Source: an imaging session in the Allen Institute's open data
# VIP cells in visual cortex come to signal a missing picture within one unrewarded hour

For ten minutes, fourteen inhibitory neurons in a mouse's visual cortex ignored the gaps in a rhythmic stream of pictures. Thirty-nine times a picture failed to appear, and no cell gave a reliable response. By the end of the hour all fourteen responded, and a missing picture moved them far more than an ordinary one did. The stream had kept the same rhythm throughout, and the mouse had earned nothing by watching it.

The cells also divided the work. One group signalled the gap best while the mouse ran. The other, quiet most of the time, signalled it mainly while the mouse sat still, sometimes in joint bursts.

## The cells and the experiment

The neurons are VIP cells, named for the vasoactive intestinal peptide they make. Other work has shown that they mainly inhibit somatostatin interneurons, which in turn inhibit the excitatory pyramidal cells. Active VIP cells can therefore release the local circuit from inhibition. Somatostatin cells inhibit VIP cells in return, and VIP cells become more active during running (Millman and colleagues, eLife, 2020).

Experience matters to them too. In mice working for rewards, VIP cells are driven by novel pictures. With familiar pictures they are suppressed, ramp up between presentations, and ramp further when a picture is left out (Garrett and colleagues, eLife, 2020). That study compared separate sessions, and left open whether viewing without reward could bring about the switch.

This Allen Institute session falls between novel and familiar. The mouse, a 135-day-old female, had been trained to report picture changes with a different set of pictures. She had met the present eight in three earlier sessions, only one of them passive like this one, and omissions in six. On this day the reward spout was withdrawn. For an hour, pictures flashed for 0.25 s with 0.5 s of grey between them. The repeating picture changed 354 times, and 181 flashes were omitted. Five minutes of grey screen came before and after, and ten showings of a 30-second film ended the session. She ran for about half of the hour.

The cells lay 175 µm deep in primary visual cortex, in layer 2/3, and carried the calcium indicator GCaMP6f. One may have been seen through its dendritic trunk rather than its body. Their signals are given as percentage changes from resting fluorescence, an indirect and somewhat slow measure of firing. A constant background in the images shrinks these percentages, most of all in dim cells. All measurements below come from this one session in one mouse.

## The omission response starts from zero

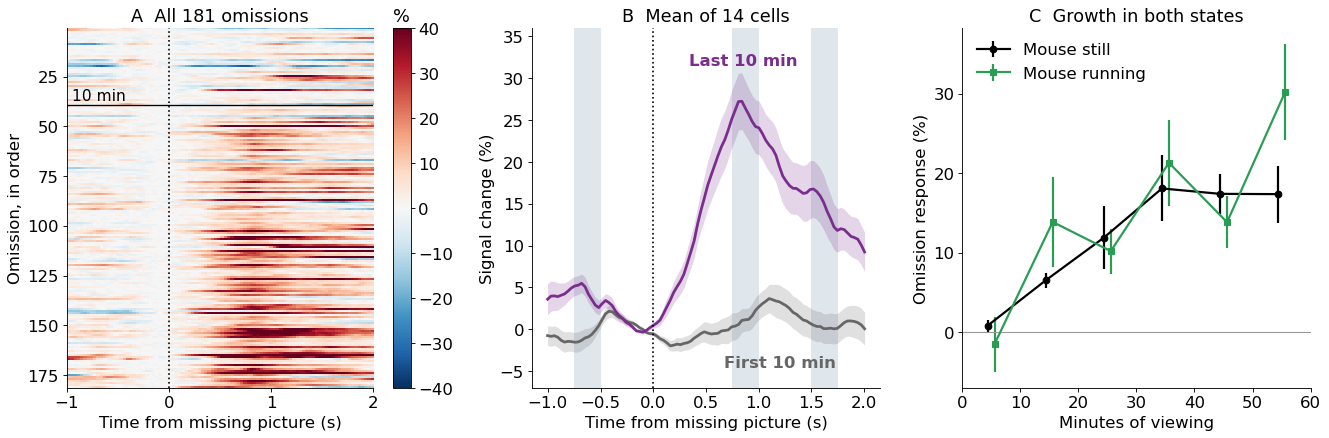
*Responses to a missing picture. The dotted line marks when it was due, and shaded bars mark pictures that were shown. Bands and error bars are standard errors across trials.*

In the first ten minutes, the cells' mean signal 0.5 to 0.8 s after a missing picture had changed by −0.2 ± 1.5%. In the last ten minutes it rose by 22 ± 3%. The number of cells responding beyond chance went from none in the first ten minutes to nine in the second, and to all fourteen in the last. With the mouse still, the response levelled off at 17 to 18% after about half an hour.

The mouse ran equally often in the two half-hours. Her pupil was wider late in the session, but this does not account for the growth. When she was still and her pupil was the same size, the response was 0.2% in the first ten minutes and 18% in the second half-hour. Her gaze also drifted, yet late omissions seen from roughly the early eye position still gave 19%.

Nor had the cells simply become easier to see. Some brightened and some dimmed over the session, probably because the focal plane slid, and the response grew about equally in both sets. The signal that running added to the running-sensitive cells hardly changed, at 56% early and 53% late. The cells were capable of large signals from the start.

Six earlier sessions with omissions had thus left no response ready for use at the start of this one. Either the state is rebuilt each day, or this was the day it first appeared for these pictures. One session cannot tell which, nor separate learning from a slow change of state, such as ceasing to expect reward. A gradual increase in omission-related firing has also been reported in electrode recordings of mixed cell types during this task (Nitzan and Buzsáki, Science Advances, 2025). What stands out here is that identified VIP cells began with no detectable response at all.

## Activity moves from after each picture to before it

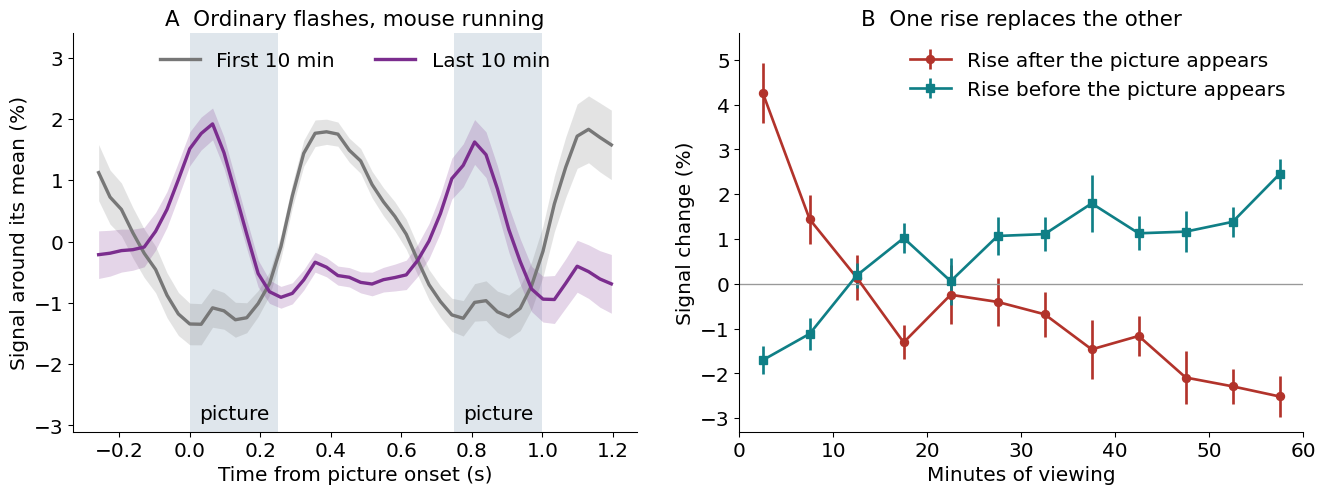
*The mean of all fourteen cells around ordinary, repeated pictures while the mouse ran.*

Ordinary flashes show what was changing underneath. Early in the hour, while the mouse ran, the population rose as each picture ended and peaked about 0.4 s after its onset. Late in the hour the rhythm had shifted by about half a cycle. The population began to climb some 0.15 s before the picture was due, peaked less than 0.1 s after it appeared, and then fell.

These swings are small, but they held over hundreds of flashes. The change in signal following picture onset went from +2.9% in the first ten minutes to −2.4% in the last. The change leading up to onset went from −1.4% to +1.9%. All fourteen cells shifted in this direction on both measures, though only about half reversed sign. Two cells supplied half of the shift after onset, and four were briefly suppressed by pictures from the start. The population crossed over at 10 to 15 minutes, about when the omission response emerged. At rest the shift was weaker, because the early rise after each picture was largely missing.

Within an hour, then, the population passed from something like the published pattern for novel pictures to the pattern for familiar ones.

The late omission response looks like the same climb left uninterrupted. It rose smoothly through the moment when the picture was due and peaked 0.84 s later, just 0.09 s after the next picture appeared. When the stream ended for good, the signal kept rising for 2.3 s past the first missing flash, although that happened only once and the mouse was changing speed.

The cells therefore need not detect an error. A drive that builds after each picture and is cut off by the next would produce both the ramp and the omission response. Somatostatin cells are a plausible source of the cut-off, since in other experiments their responses grew as a stimulus became familiar over days (Hayden and colleagues, Journal of Neuroscience, 2021). My guess is that repetition strengthens picture-locked inhibition, and with it a delayed rebound. A learned timing signal from elsewhere in the brain would fit as well. The interval between pictures never varied, so these accounts cannot be separated here.

## The cells say little about which picture is shown

A change of picture was the event this mouse had been trained to report. It added only 0.9 ± 0.3% to the population's signal, less than a tenth of the omission response averaged over the hour, which was 12%. Picture identity explained about 1% of a typical cell's flash-to-flash variation. Together the cells identified which of the eight pictures was on the screen on 23% of held-out flashes, where chance is 12.5%. The omission response did not depend detectably on which picture was missing (p = 0.19).

This would be expected if each VIP cell pools input from many excitatory neighbours with different preferences. Such a cell would keep the timing of the stream and lose most of its content.

## Running cells and burst cells

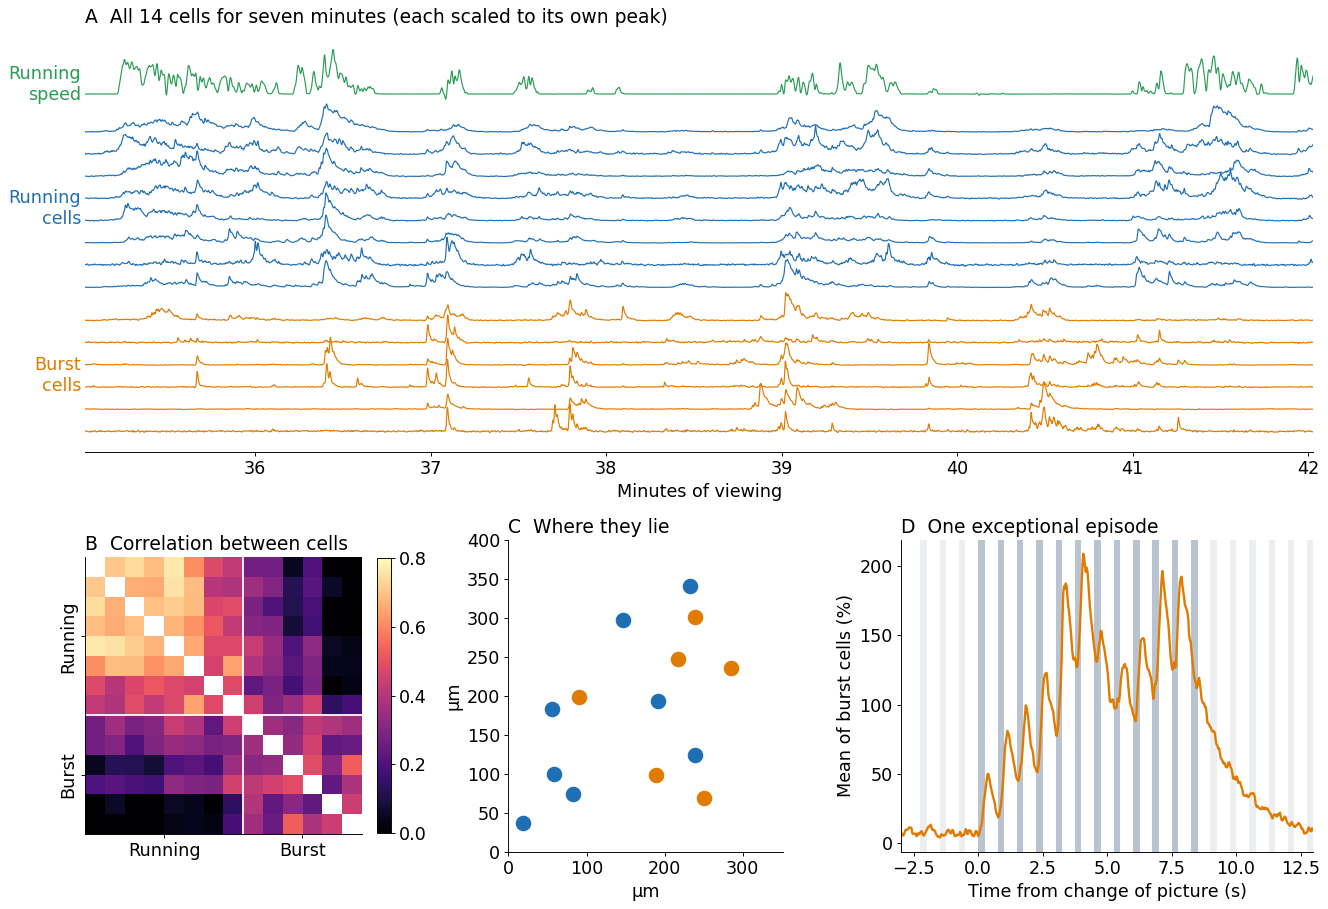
*Two intermingled groups of VIP cells. In B, white squares on the diagonal are each cell with itself. In D, darker bars mark the twelve flashes of one picture.*

The cells fell into a group of eight and a group of six, with the same membership in the first and second half-hours, though the boundary was less clear on the grey screens.

The eight, which I will call running cells, behaved as VIP cells are expected to. Their mean signal was 8% at rest and 53% during running. Speed and pupil size predicted a median 48% of their variation in held-out stretches of the recording. They were slow to engage: across 69 starts from rest they took 2.0 s to reach half their running level, against 0.2 s for speed and 0.5 s for the pupil. The indicator contributes to this lag, and a slow modulator such as acetylcholine may do so too.

The other six, the burst cells, averaged 6% whether the mouse ran or rested. Speed and pupil predicted less than 5% of their variation. A typical burst cell spent 3% of the hour above a signal of 30%, whereas a typical running cell spent 31%. Burst cells were also dimmer, but the contrast remained when each cell was judged against a quarter of its own peak, at 1% of the hour against 8%.

When burst cells did fire, they often fired together. At least four of the six rose sharply at once on 63 occasions in the session, where independent timing would give about one. The running cells rose with them on about three quarters of these occasions. Correlations averaged about 0.6 among running cells, 0.4 among burst cells and 0.2 between the groups. With the effects of speed and pupil removed, both groups had an internal correlation of 0.36, against 0.23 between them. Brain movement explained almost none of this. Removing the fluorescence shared with surrounding tissue lowered all the correlations but preserved the grouping.

The groups were intermingled, and correlation hardly depended on distance between 36 and 371 µm. A weak advantage for near neighbours appeared once behaviour was discounted, but could not be separated from shared background fluorescence. Common inputs that select particular cells, or connections within each group, are a more likely explanation than local patches.

Once, the burst cells showed how much they hold in reserve. Eight minutes into the stream, while the mouse ran, a change of picture set off eleven successive flash-locked bursts that reached a mean signal of 209%. Over that run of the picture they averaged 111%. Its other 44 runs gave a median of 3% and never more than 17%, including some with similar running and gaze. The brain was steady at the time. The episode suggests that a strong visual input to these cells is normally held in check, but what released it is unknown.

## Running shifts the gap signal towards one group

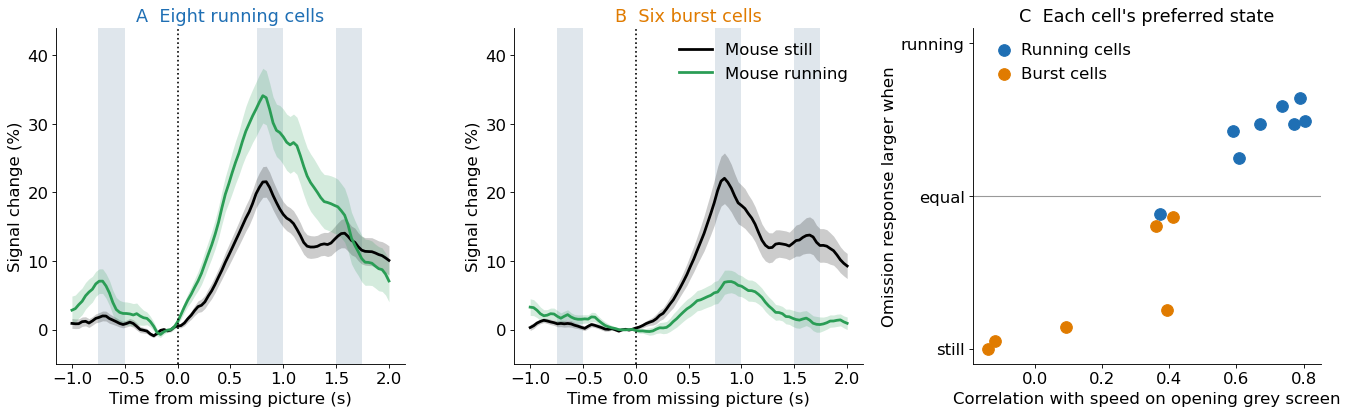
*Omission responses after the first twenty minutes, from 55 omissions at rest and 42 during running. In C, each dot is a cell, and height is the difference between its running and resting responses relative to their combined size.*

Averaged over all cells, the established omission response seemed indifferent to behaviour: 16% at rest and 19% during running. That average hides two opposite effects. At rest both groups responded. Running raised the response of the running cells from 17% to 29%, and lowered that of the burst cells from 15% to 5% (each p < 0.01). Seven of the eight running cells gained, and four of the six burst cells all but lost their response. The other two burst cells were only modestly and unreliably reduced.

The burst cells responded unevenly from trial to trial. An omission set off a joint burst on 16 of 55 occasions at rest and on 2 of 42 during running. More than a third of their joint bursts during the picture stream began within a second of a missing picture, a window covering under 5% of the time. Startle does not explain this. Omissions at rest brought no detectable running or pupil dilation, and the response was just as large when the mouse stayed still for seconds afterwards. Nor did running prevent bursting as such, since nearly half of the joint bursts in the stream came while she ran.

The groups differed around ordinary pictures as well. During running in the last ten minutes, seven of the eight running cells clearly fell while a picture was on the screen, and no burst cell did. Five of the six burst cells had risen with the pictures during running in the first ten minutes, but by the last ten only one clearly did so. Most burst cells thus lost a response to pictures during running over the same hour in which they gained a response to gaps at rest.

Molecular subtype is a possible cause of the split. Bugeon and colleagues (Nature, 2022) found that most VIP cells in this area are more active during running, but that one type, which they provisionally place in layer 1, shows the opposite behaviour. Across inhibitory subtypes, such preferences tracked the expression of excitatory and inhibitory acetylcholine receptors. No molecular markers were measured here, so that link is a guess. If the two groups have different targets, the same missing picture could disinhibit different parts of the circuit at rest and on the move.

## A blank screen already reveals each cell's role

The division of labour could be read before the first picture appeared. A cell's correlation with running speed during the opening five minutes of grey predicted whether its omission response, twenty or more minutes later, would favour running or rest. The rank correlation across the fourteen cells was 0.94. The cells spread along this relation with several in the middle, so the two groups may be the ends of a continuum.

Pairs that fluctuated together on the grey screen also did so during pictures. The two patterns of pairwise correlation matched at 0.78 for the opening grey period and 0.73 for the closing one, or about 0.5 once shared sensitivity to speed and pupil was discounted.

Joint bursts were the exception. None occurred on the opening grey screen, although the mouse was still for about two thirds of it. Four occurred on the closing one, all during running and three within ten seconds of the last picture. Stillness and a blank screen were not enough to produce them. Each cell's link to behaviour seems to be a standing property, perhaps set by its receptors and wiring, while its response to a gap can change within the hour.

## Continued stimulation holds the running cells down

Late in the session, at similar running speeds and pupil sizes, the running cells averaged 91% on the grey screen, 68% during flashed pictures and 38% during the film after its first showing. All eight were least active during the film, and six were most active on grey. The more continuous the visual input, the less active the group was. This agrees with the known suppression of VIP cells by high-contrast stimuli, though each condition came in a single block.

The start of a stimulus seemed to have the opposite effect. The very first pictures lifted the population from 19% to 88% within seconds. The mouse had begun to run 2.7 s earlier, which probably contributed, but the jump was steeper than at the same stage of any of 49 other sustained starts. The start of the film produced the largest population signal of the session, although the mouse also sped up then. The mean signal fell from 95% on the first showing to 41% on the second and 13% on the third, while she kept running. It then stayed between 15% and 37%.

The film may repeat in about a minute what the pictures did over tens of minutes, with a fresh stimulus exciting these cells and a continuing one coming to suppress them. Excitation that adapts while inhibition persists or grows could explain both, though neither input was recorded. On that reading, VIP cells loosen inhibition in the cortex when something new begins. Once it has become routine they do so when it pauses, and the animal's movement shifts which of them contribute most.

